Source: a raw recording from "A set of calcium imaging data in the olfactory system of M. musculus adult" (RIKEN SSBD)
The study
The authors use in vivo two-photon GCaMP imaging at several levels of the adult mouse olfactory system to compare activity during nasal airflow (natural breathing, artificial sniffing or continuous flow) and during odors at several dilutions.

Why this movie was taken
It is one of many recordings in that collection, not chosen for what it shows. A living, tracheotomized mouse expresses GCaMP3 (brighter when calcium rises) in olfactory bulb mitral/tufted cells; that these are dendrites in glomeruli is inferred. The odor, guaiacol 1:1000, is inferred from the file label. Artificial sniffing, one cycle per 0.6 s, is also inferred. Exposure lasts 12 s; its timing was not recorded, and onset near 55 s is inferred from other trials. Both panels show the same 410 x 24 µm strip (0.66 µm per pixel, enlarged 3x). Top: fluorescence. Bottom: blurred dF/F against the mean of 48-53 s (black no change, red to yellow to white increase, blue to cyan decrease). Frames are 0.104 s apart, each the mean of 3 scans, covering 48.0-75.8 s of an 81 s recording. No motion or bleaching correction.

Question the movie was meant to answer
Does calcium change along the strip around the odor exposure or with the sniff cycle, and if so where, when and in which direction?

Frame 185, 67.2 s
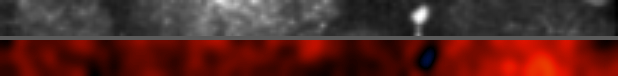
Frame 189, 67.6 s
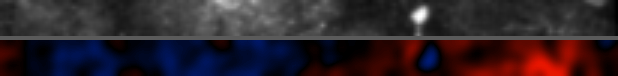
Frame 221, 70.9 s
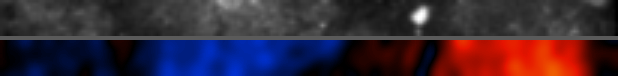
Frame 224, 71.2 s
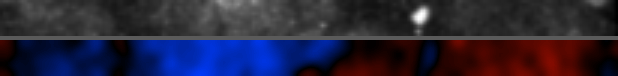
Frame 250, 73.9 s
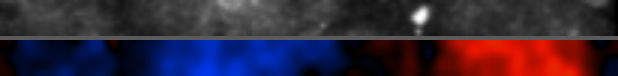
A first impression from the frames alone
A glomerulus nearly silent to airflow becomes sniff-locked only after odor, following a two-cycle pause. Before odor this tuft swings about 3%. When the presumed guaiacol ends it misses the peak due near 67.2 s and barely peaks at 67.8 s. From 68.4 s it is re-excited about every 0.6 s. Peaks grow from about 20% to 30% by 70.9 s, then hold at 21-25% to the end, with lows near 5-10%. Simple washout should start strong and fade, so pause, growth and plateau need another process. Guesses: sensitized mechanosensory or basal drive in these sensory neurons, relief from post-odor inhibition, late odor release from mucosa, or a nasal metabolite of guaiacol acting on the same receptor. Low resting fluorescence enlarges dF/F, but it did so before odor too. The summary says other trials show the same; that is not visible here.

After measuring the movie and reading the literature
Sniff rhythm returns after odor and a pause
In four of four recordings of one spot in one mouse's smell center, the presumed end of a 12-second smell was followed by about two sniff cycles with almost no rhythm and then by at least 7 seconds of following the sniffs 3.6 to 5.1 times more strongly than before the smell; the cause was not tested, and leftover odor is the likeliest guess.

What could not be tested comes first: there is no nasal odor sensor, flow trace, blank valve switch or dilution series, so the cause is open. What is seen comes from four trials of one glomerulus, presumably in one mouse.

Each glomerulus gathers sensory neurons of one receptor type, and airflow alone drives some of them. Here the second glomerulus (G2) follows every artificial sniff before odor and the third (G3) barely does. After odor, G3's rhythm is 3.6-5.1 times its pre-odor size in 4 of 4 movies, across its left, middle and right thirds. The weak pre-odor rhythm is above off-frequency noise, so G3 was never fully silent.

For the first two cycles after odor, single-cycle swings are 0.7-2.0 units in 4 of 4, about pre-odor size. An injected 7-unit rhythm would have been recovered, and G2 keeps its rhythm, so sniffing continued. The return begins with a step at the third cycle (2.8-6.6 units) and reaches 7.8-9.6 at the seventh. My earlier smooth rise came partly from overlapping windows. The plateau is flat in 3 of 4 trials and falls in 1.

Processing could not create this: frame averaging weakens a 0.6 s rhythm by about 5%, the change is in raw display units, and movement, saturation and neuropil are too small. The excerpt does hide how the state ends.

The first reader said simple washout should start strong and fade. Washout alone does fail. Washout with recovering sensitivity could give a pause and plateau, but my fit is permissive. I favor residual guaiacol at about 50%: G3 has the largest relative response and stays raised in 4 of 4, and G1 shows no comparable return. Fast recovery is assumed; published habituation recovers over minutes. G3's lag behind G2 is 44-60 degrees before odor, 12-14 late in odor and 39-56 after. This fits weak odor or amplified airflow drive (23%), and is weak evidence because G1 has a similar pre-odor lag. Altered bulb inhibition (17%) is open: most of G2 loses rhythm as G3 gains it. G2's left part keeps 0.75-0.86 of its rhythm, which speaks against a large flow change.

The probable source, Iwata and colleagues 2017, could not be read and may plot these traces. The nearest opened paper, PMC13066794, shows long post-odor activity in mouse glomeruli, but inverted relative to odor. What is left as new is the pause and sniff-locked return in an odor-excited glomerulus. A purged line, blank switch and lower dilutions with a nasal odor sensor would decide.

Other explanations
1. Gain-up of the existing airflow or basal drive, about 23%. For: pre- and post-odor lags match within 4-21 deg in 4 of 4. Against: weak residual odor predicts late phase too; G1 has a similar pre-odor lag (33-48 deg), so that lag is not special to G3; the pre-odor rhythm may itself be trace odor from earlier trials.
2. Bulb circuit change (altered lateral inhibition, rebound), about 17%. For: G2's level and rhythm fall over the 2-3 s in which G3's grows; middle of G2 drops to 0.31-0.45 and right part to 0.20-0.28 of the pre-odor rhythm in 4 of 4. Against: correlation only.
3. Odorous metabolite, about 5%. Published metabolite drive is delayed but weakly sniff-modulated (PMC13684750); this rhythm is strong.
4. Flow or valve change at offset, about 3%. The left part of G2 keeps 0.75-0.86 of its rhythm in 4 of 4 and all of G2 keeps its rhythm in the pause, which speaks against a large flow change; no trace exists.
5. Motion, neuropil spill, dF/F scaling, noise, about 2%. Rejected by raw units, spatial map, off-frequency and centroid checks.

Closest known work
- PMC13066794 (opened, passages; nearest): two-photon mitral/tufted dendrites in mouse glomeruli keep odor information through the 50 s after odor. Same: long post-odor state. Differs: OFF pattern inverted, whereas G3 is excited during odor and again after. Left as new: in one glomerulus already excited by odor, a two-cycle pause and return of a sniff-locked rhythm near its pre-odor phase.
- PMC6397952 (opened, passages): cells responding to concentration decrements; differs in spiking at steps, no pause then return seen.
- PMC3578271 (opened, passages): transient OFF responses in juxtaglomerular cells; differs in cell type and duration.
- PMC4585128 (opened, passages): glomerular habituation after 30 s odor, put down to sensory adaptation; recovery over minutes.
- PMC13116878 (opened, passages): basal glomerular activity partly driven by airflow, slightly by ambient odor; cites the probable source paper.
- PMC13684750 (opened, passages): metabolite-driven delayed glomerular responses during odor; guaiacol not seen.

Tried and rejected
Rejected:
- Noise; low F0 inflating dF/F; movement or neuropil spill; rhythm masked by decay in the pause; stopped sniffing in the pause.
- Frame averaging: 3-scan frames reduce a 0.6 s rhythm by only about 5%. Display smoothing is spatial, and the effect is in all thirds of G3. The 48-75.8 s excerpt hides the return to baseline and the trial interval.
Measurements against my own reading:
- Overlapping windows exaggerated smooth growth.
- One of 4 trials declines late.
- G1's pre-odor lag resembles G3's, so phase is weak evidence.
- Loss of rhythm in G2 is not uniform, so 'airflow-driven G2 loses rhythm' in my first report was too broad.
- A pre-onset rise in G3 (+8.5%) appears in 1 of 4 and is not used as evidence of odor leak.

